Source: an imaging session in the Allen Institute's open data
# A motor cortex neuron that doubled its bursts as the easy rewards ran out

For thirteen minutes, one neuron in a mouse's motor cortex was wired to a water spout. When the cell brightened, the spout moved towards the mouth. The mouse collected 90 rewards in a row and never got faster, so its performance gives no hint that anything was learned.

The neuron tells a different story. For nine minutes its bursts were hardly needed, because noise and the glow of the surrounding tissue could bring the spout in. As the image faded and that help dwindled, the cell doubled its rate of bursts. None of the 184 other active cells rose so clearly. Three minutes later the cell fell quiet and the mouse missed three trials running.

Driving a cell in this circuit with light usually caused a slight, brief suppression of its surroundings, to the same degree before and after the task. One pair broke the rule: stimulating one site repeatedly activated a cell on the far side of the field.

## The circuit and the experiment

Layer 2/3 of motor cortex is a network of excitatory pyramidal cells held in check by local inhibitory neurons. It combines sensory and other long-range input and passes the result to the deeper layers that help command movement. In natural learning it is hard to know which of its cells matter. A brain–computer interface settles that by making reward depend on one chosen cell, the conditioned neuron.

This mouse was a head-fixed male, nearly seven months old. Its excitatory neurons made the calcium indicator jGCaMP8s, which brightens when a cell fires. A two-photon microscope imaged one plane of primary motor cortex, 122 µm deep, 58 times a second. Of 413 cells identified, 185 had activity clearly above the noise, and these are the population described here. Activity is given as ΔF/F, the percentage change from resting brightness. The neuropil, the mesh of axons and dendrites between cell bodies, gives a separate, pooled signal.

Each of the 94 trials began with the spout pulling back and a tone. The spout then stepped closer whenever the conditioned neuron's brightness passed a fixed threshold, faster the brighter it was. It had ten seconds to take the 13 steps to the mouth. The mouse knew the routine, typically licking 0.11 s after arrival and taking nine licks. Before and after the task, a second laser stimulated 52 sites in turn, using the light-gated channel ChRmine.

In other mice on this task, the conditioned neuron grows more active over tens of trials while most cells change little (Daie and colleagues, 2026, a preprint). The measurements below come from one session in one mouse. Pupil size and body movement were not available, and the mouse sat in a tube, so it did not run.

## At first the neuron was barely needed

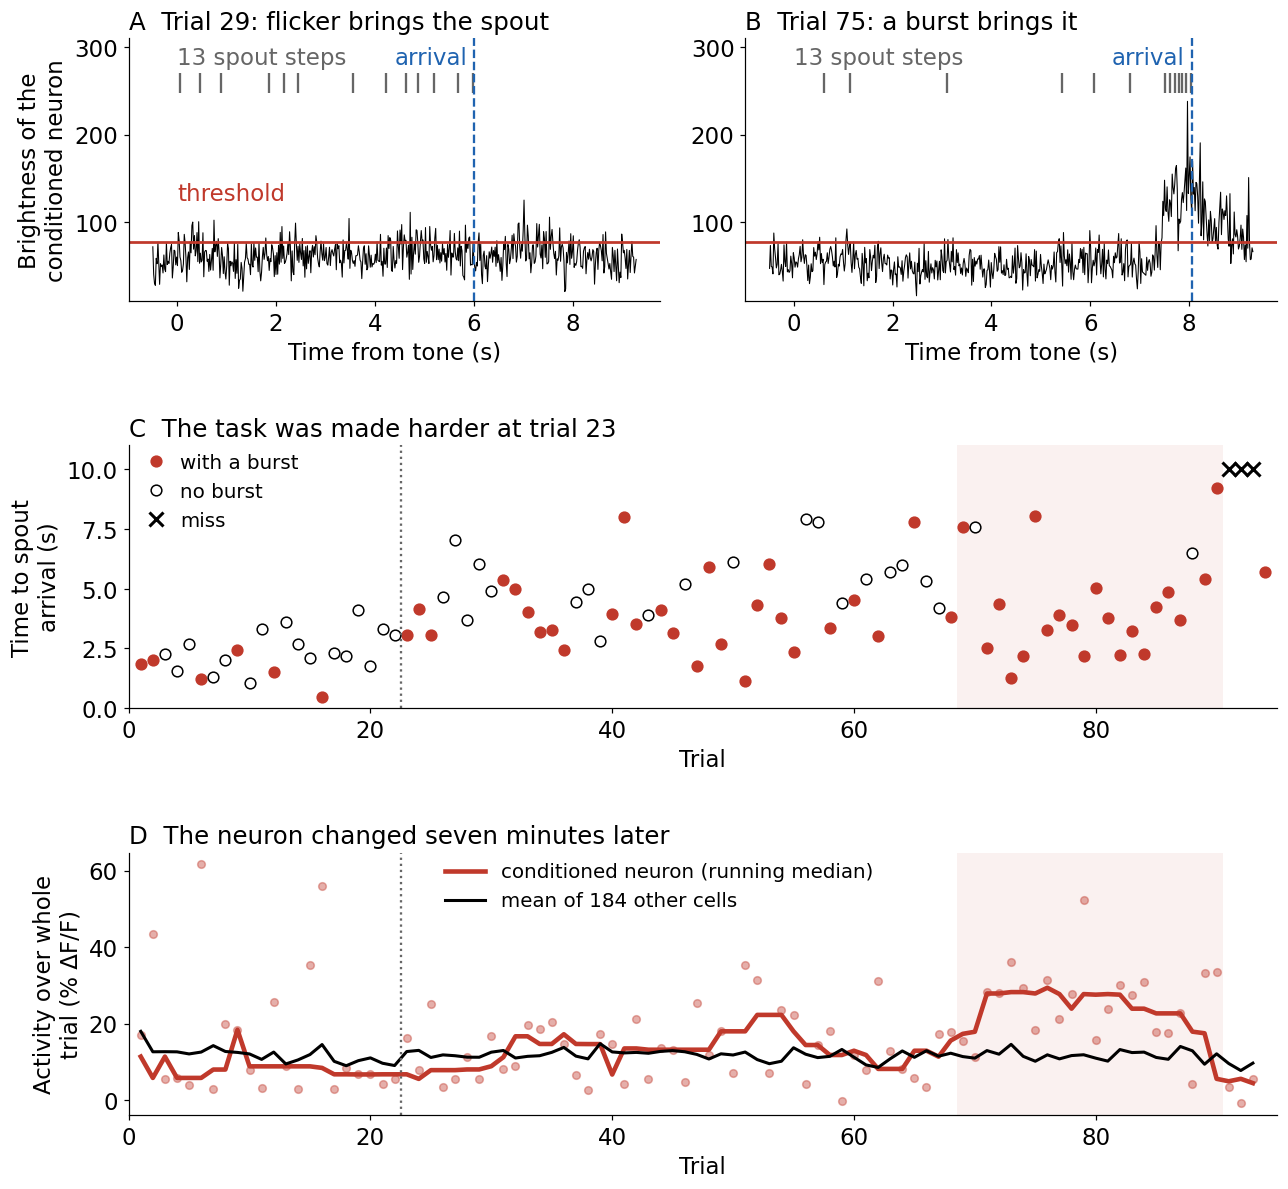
The threshold sat so close to the cell's resting brightness that ordinary flicker kept crossing it (panel A). On 16 of the first 22 trials the spout arrived without a single burst, meaning a calcium event above 70% ΔF/F. Between bursts, the signal was over threshold in 31% of images, against 13% when the neuropil was at rest. The flicker is probably photon noise lifted by the neuropil, which brightens during trials, and by spikes too small to resolve. Even these rewards owed something to cortical activity.

The task then became harder in two ways. At trial 23 the experimenter widened the brightness range needed for full speed 2.4-fold. The median time to arrival doubled, from 2.2 to 4.3 s (panel C). The neuron did not compensate. It burst 6.3 times a minute before the change and 6.7 times a minute over the next 46 trials, 19 of which were still won without a burst.

The second change was gradual. Resting brightness across the field fell by about 17% during the task, through bleaching or some optical drift, while the threshold stayed put. Between bursts, the spout took 5.4 steps a second in the early trials, 2.4 in the middle trials and 1.5 in trials 69 to 90. At the late rate, 13 steps would use nearly nine of the ten seconds allowed. Waiting for the spout was ceasing to be a safe strategy.

## One cell changed, and it changed late

Around trial 69 the conditioned neuron's burst rate rose from 6.7 to 13.1 a minute. Its activity averaged over whole trials went from 14% to 26% ΔF/F (panel D), and 20 of the next 22 rewards came with a burst. Bursts now accounted for about 65% of the spout's steps, up from 27%. In the last second before arrival, activity rose from 28% to 73%. In the second before the tone it stayed at 11–12%.

That apparent timing is largely automatic, since a burst that delivers the spout must precede arrival. Bursts were about twice as frequent during trials as between them, both before and after the change. The doubling of bursts per minute is not automatic. Nor is it an illusion caused by the dimmer baseline, because the cell's signal above rest also grew by 47% in absolute brightness. None of 2,000 reshufflings of trials 23 to 90 produced as large a step.

The other 184 cells averaged 12% ΔF/F in both periods. The conditioned neuron's rise was 5.2 standard errors, and the next most reliable rise was 2.7 (next figure, panel C). It still ranked first when every cell was allowed its own best moment of change. Its 13 closest neighbours gained only half a percentage point. The selectivity was not perfect: cells that had earlier fluctuated with it tended to gain slightly (rank correlation about 0.2), and one erratic cell gained almost as much in absolute terms.

The mouse's income was unchanged, at 6.9 rewards a minute in both the middle and late trials. The extra bursts made up for what the fading signal had taken away.

A plausible reading is that reinforcement could single out this cell only when its bursts began to decide the outcome. That is a guess. Seven minutes of practice might have produced the same change without any fading. The cell also produced a few very large bursts in the first two minutes, and its late average was not reliably above that opening level. It used an existing ability more regularly.

## The circuit tracked the spout whatever moved it

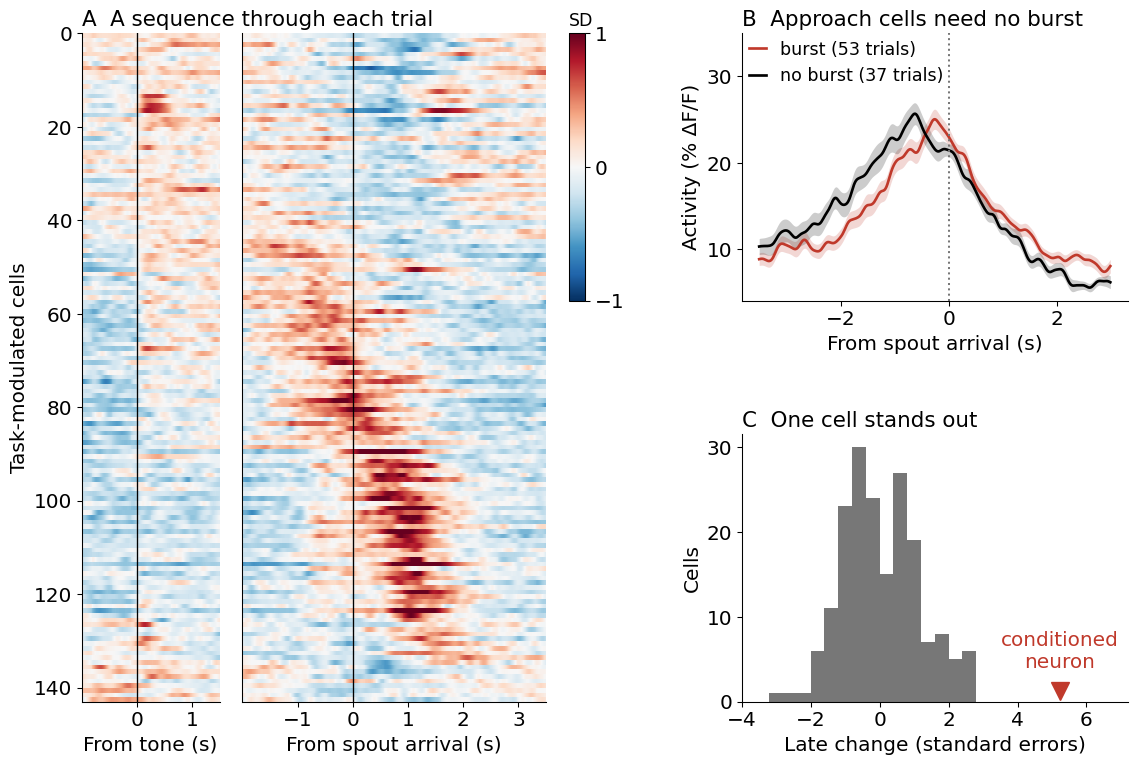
Most active cells, 143 of 185, followed the structure of the trial more closely than chance allows. Together they formed a sequence (panel A, with cells ordered on one half of the trials and shown on the other). Seventeen preferred the wait before the tone, 36 the tone, 37 the last second of the approach, 45 the reward and 8 the period after drinking. The borders are soft. About 70% of these cells kept the same preference in odd and even trials, and the two smallest groups mostly disappear if less neuropil glow is subtracted.

The trials won by flicker make a natural experiment, because the spout came in without a burst from the cell meant to drive it. The approach cells behaved much the same either way (panel B). Leaving out the conditioned neuron, they rose by 16 percentage points on the 37 burst-free trials and by 15 on the other 53. They began to climb at about the spout's fourth step and levelled off near the tenth.

This ramp therefore does not depend on the conditioned neuron's bursts. It more likely reflects sensing the spout and getting ready to lick. In the published apparatus a pole on the spout lets the whiskers report its distance, and here the tongue touched the spout ahead of arrival on 46 of 90 rewarded trials. The ramp was also present on the 14 burst-free trials with no early contact, although licks into the air would have gone unseen.

The reward cells peaked later, typically 0.9 s after the water. They did not simply count licks. Their response was no larger when the mouse licked more, and its timing did not follow the end of licking. Swallowing or a shift of posture could drive them as easily as reward itself.

## The neuron fell into step with the approach cells

The approach cells did not grow stronger when the conditioned neuron did. They reached 23% ΔF/F before arrival in the middle trials and 24% in the late ones. What changed was the conditioned neuron's relationship to them. Its correlation with their average activity rose from 0.16 to 0.44. Its correlation with the field's neuropil rose from 0.12 to 0.49, the largest increase of any cell, although it had been 0.32 in the opening minutes.

The apparatus alone could produce about half of the rise with the approach cells, since a burst moves the spout and they follow the spout. Away from the moment of arrival, the late correlation was only 0.06. The order of events gives only a weak hint that influence also ran the other way. The approach cells were already climbing before about three-quarters of bursts, but also before nearly two-thirds of comparable moments without one.

The approach cells do appear to be a standing group. In a separate 99-second recording with no task, they were more correlated with one another than randomly chosen cells were (0.046 against 0.013).

One possible mechanism is that the conditioned neuron became more responsive to input already arriving as the spout drew near. Another is that the mouse began to repeat a particular movement that happens to recruit this cell. Either could close a useful loop, in which a nearing spout excites the neuron and the neuron brings the spout nearer. This recording establishes neither.

## Responses faded around the only misses

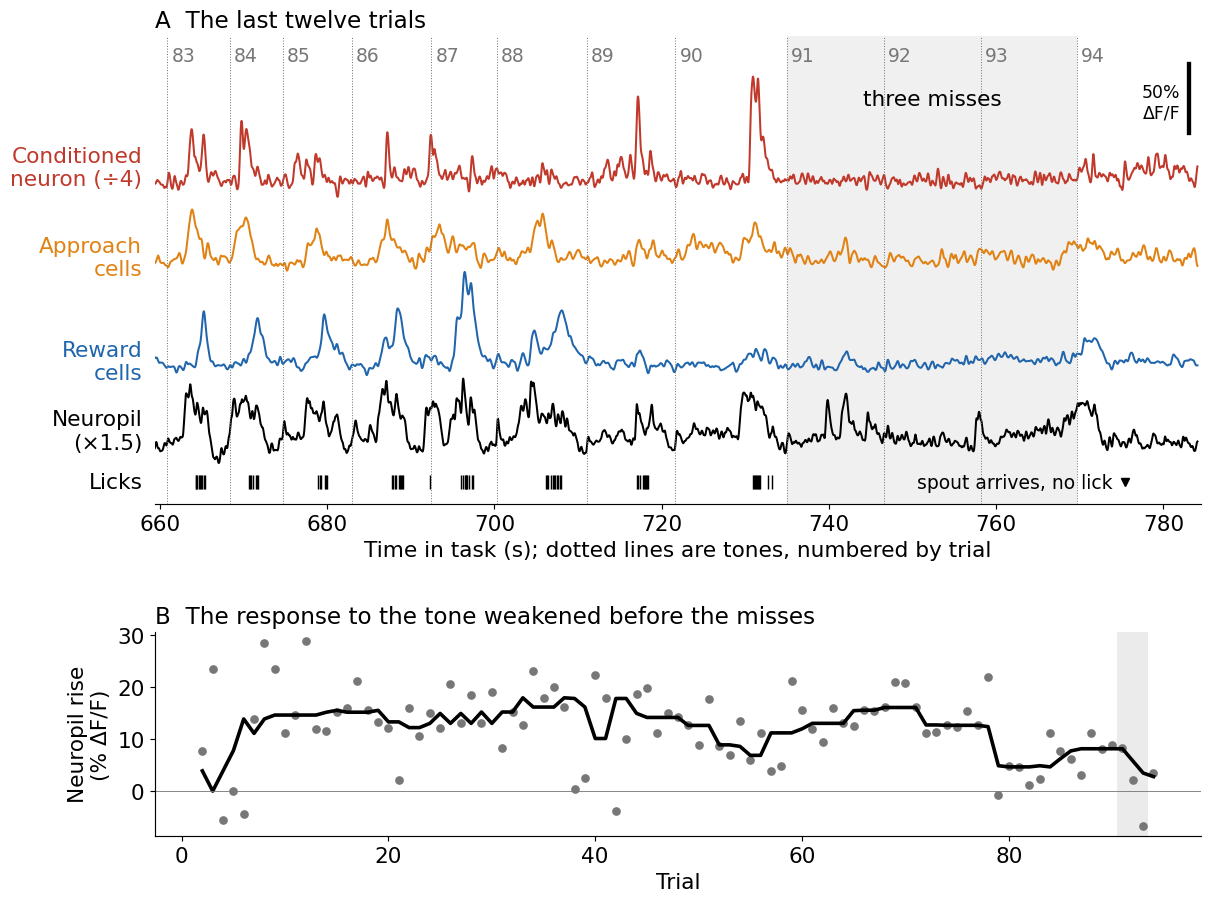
The tone, which came just after the spout pulled back, was followed within about a tenth of a second by a field-wide rise in the neuropil. It averaged 13.5% ΔF/F and showed no steady adaptation through trial 78. Over trials 79 to 90 it averaged only 5.7%, although the mouse was still earning every reward (panel B). The tone-preferring cell bodies held up better, slipping from 7.4% to 6.3%.

On trials 89 and 90 the reward cells barely responded (panel A). They reached 11% and 15% ΔF/F, against a usual 32% and a resting level near 9%. Yet the mouse licked eight times on each trial, close to its usual nine. The conditioned neuron was still capable, and produced its largest burst of the session on trial 90.

Then came the only three misses. The conditioned neuron made no bursts for 35 s. It had paused for longer twice early on, but now flicker supplied only 8, 10 and 11 of the 13 steps. The approach cells ignored those steps. They stayed within 2 percentage points of rest at spout positions that normally raised them by 15. With no approach or reward response, the share of cells active at any moment fell from 4.7% to 3.0%. The pattern of resting brightness across cells changed little, which argues against a slip of focus, and two previously quiet cells became active for about 9 and 13 s. On the last trial the spout arrived, and the mouse did not lick in the 1.8 s before the task was stopped.

Satiety or falling arousal is a plausible cause. If so, these responses depend on the animal's engagement as well as on sound, spout and licking. The evidence is one episode, however. The tone response had dipped briefly before, and the reward cells were at least as weak on trials 61 and 62, with no miss following.

## Stimulating one site suppressed its surroundings

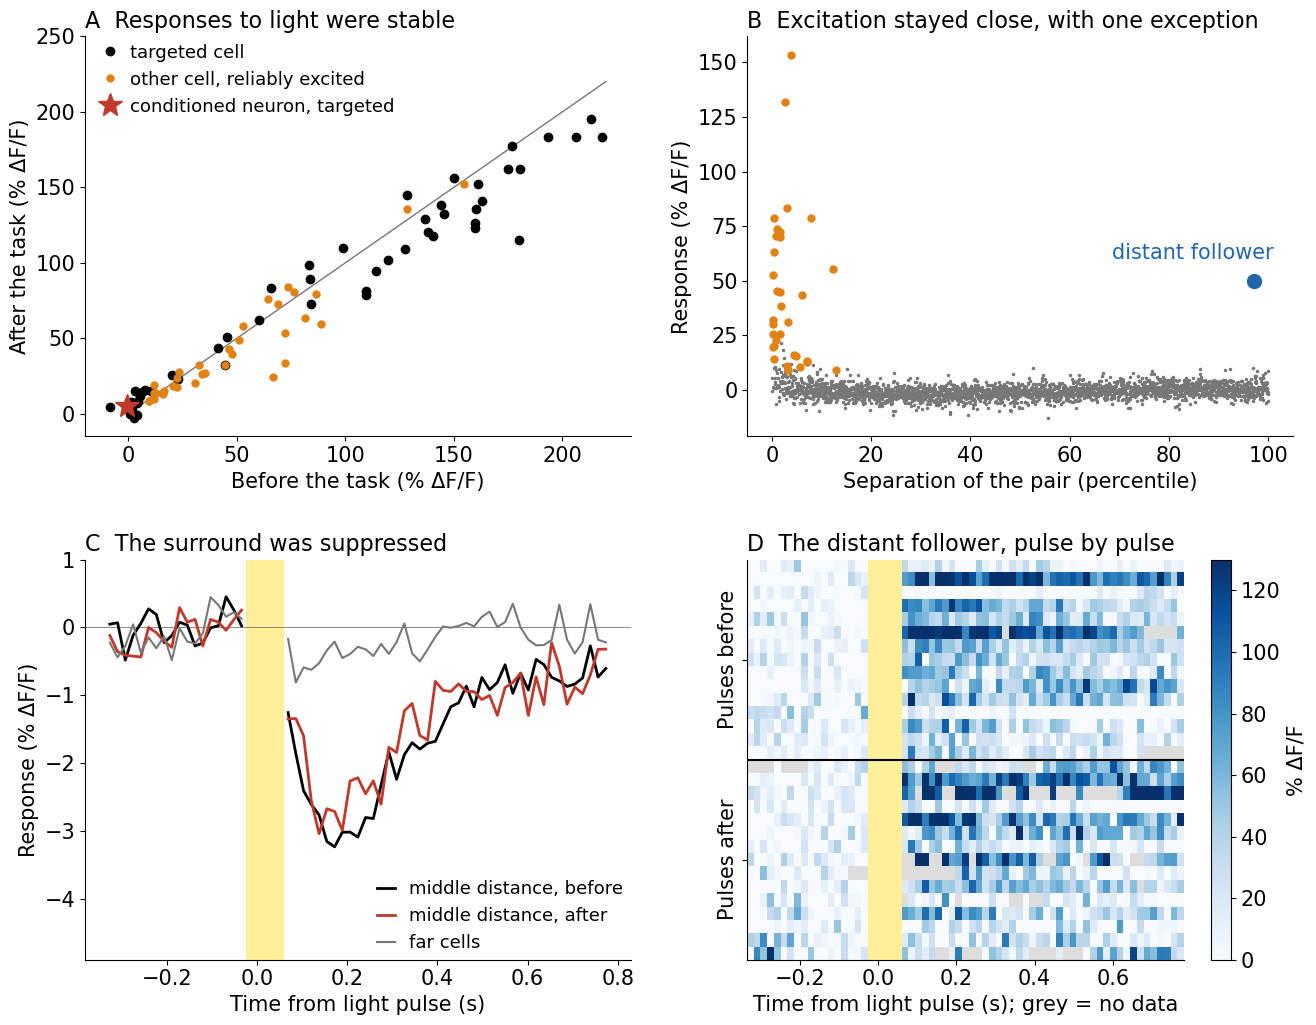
Each stimulation period delivered about a thousand brief light pulses, roughly one a second. Of the 52 targets, 35 responded strongly. They answered 97–99% of pulses, with a median response of 138% ΔF/F before the task and 120% after. The other 17 responded weakly or not at all, probably because they carried little ChRmine. The conditioned neuron was among them, so its outputs could not be tested.

Reliable excitation of a second cell was rare, appearing in both periods for 34 of 2,652 possible pairings. Of these, 31 were in the closest tenth of pairs (panel B; separations are estimated and give only a ranking). Most of this is probably stray light. Among close pairs, 30 of 191 showed excitation when the receiving cell was itself light-sensitive, against 1 of 63 when it was not.

Farther out, the sign reversed. Cells at middle distances dimmed by an average of 2.5% before the task and 2.2% after it. The dip was deepest about 0.2 s after the pulse and had largely recovered by 0.5 s (panel C). It followed 34 of the 35 effective targets before the task and 31 afterwards. The most distant cells dimmed by only about 0.4%, which argues against a detector artefact. Pulses aimed at unresponsive targets produced a dip of about 1%, perhaps by exciting unseen neighbours, so the targeted cell cannot be credited with all of it. These signals include neuropil, so they describe the local tissue as well as the cell bodies.

The probable route is through inhibitory neurons, which this indicator does not show. In living mouse cortex, input from a single pyramidal cell can fire a parvalbumin interneuron, which then inhibits other pyramidal cells (Jouhanneau, Kremkow and Poulet, 2018). An excitatory centre with a suppressive surround has been found in auditory and parietal cortex (Khoury, Ferrone and Runyan, 2025), and by Daie and colleagues in motor cortex. Such a surround could help keep one cell's extra firing from spreading.

The task left no detectable mark on this map. Direct responses kept their relative sizes (correlation 0.94, panel A), as did the 34 excitatory effects. Of about 2,600 remaining pairings, eight changed by more than three standard errors, about the number expected by chance. The conditioned neuron was suppressed by a few per cent in both periods, and it gained no detectable excitatory partner.

Daie and colleagues did find changes in connectivity, across many mice and between daily sessions. The result here is a weak test by comparison. It samples a few dozen inputs to the conditioned neuron, and a change in any one of them would have needed to reach about 20% ΔF/F to stand out.

## One distant cell followed a single target

One pairing fitted neither stray light nor suppression. Stimulating one target activated a cell farther from it than 97% of pairs were from each other, although this cell's position is less certain than most. The follower brightened by 51% ΔF/F before the task and 49% after (panel D). None of a million random selections of pulses gave a response that large in either period. It was the only reliable long-range excitation in the map.

The follower was not appreciably light-sensitive, responding by only 4–7% when the laser was aimed straight at it. It also behaved differently from directly driven cells. It answered 21 of 30 pulses, sometimes with more than 100% ΔF/F and sometimes with nothing, while the target responded every time. The size of its response was unrelated to the size of the target's.

That is how a cell would behave if a powerful synaptic input brought it near threshold and its own fluctuating state decided the rest. One spike in a pyramidal cell normally has little effect on the firing of another, as Jouhanneau and colleagues found, but the target here probably fired a burst. A single synaptic connection is not proven. The pulse also excited cells beside the target, and a relay through unseen neurons is possible. Whatever its wiring, this route carried activity across a field in which the usual effect was suppression, and it was just as strong after the task as before.

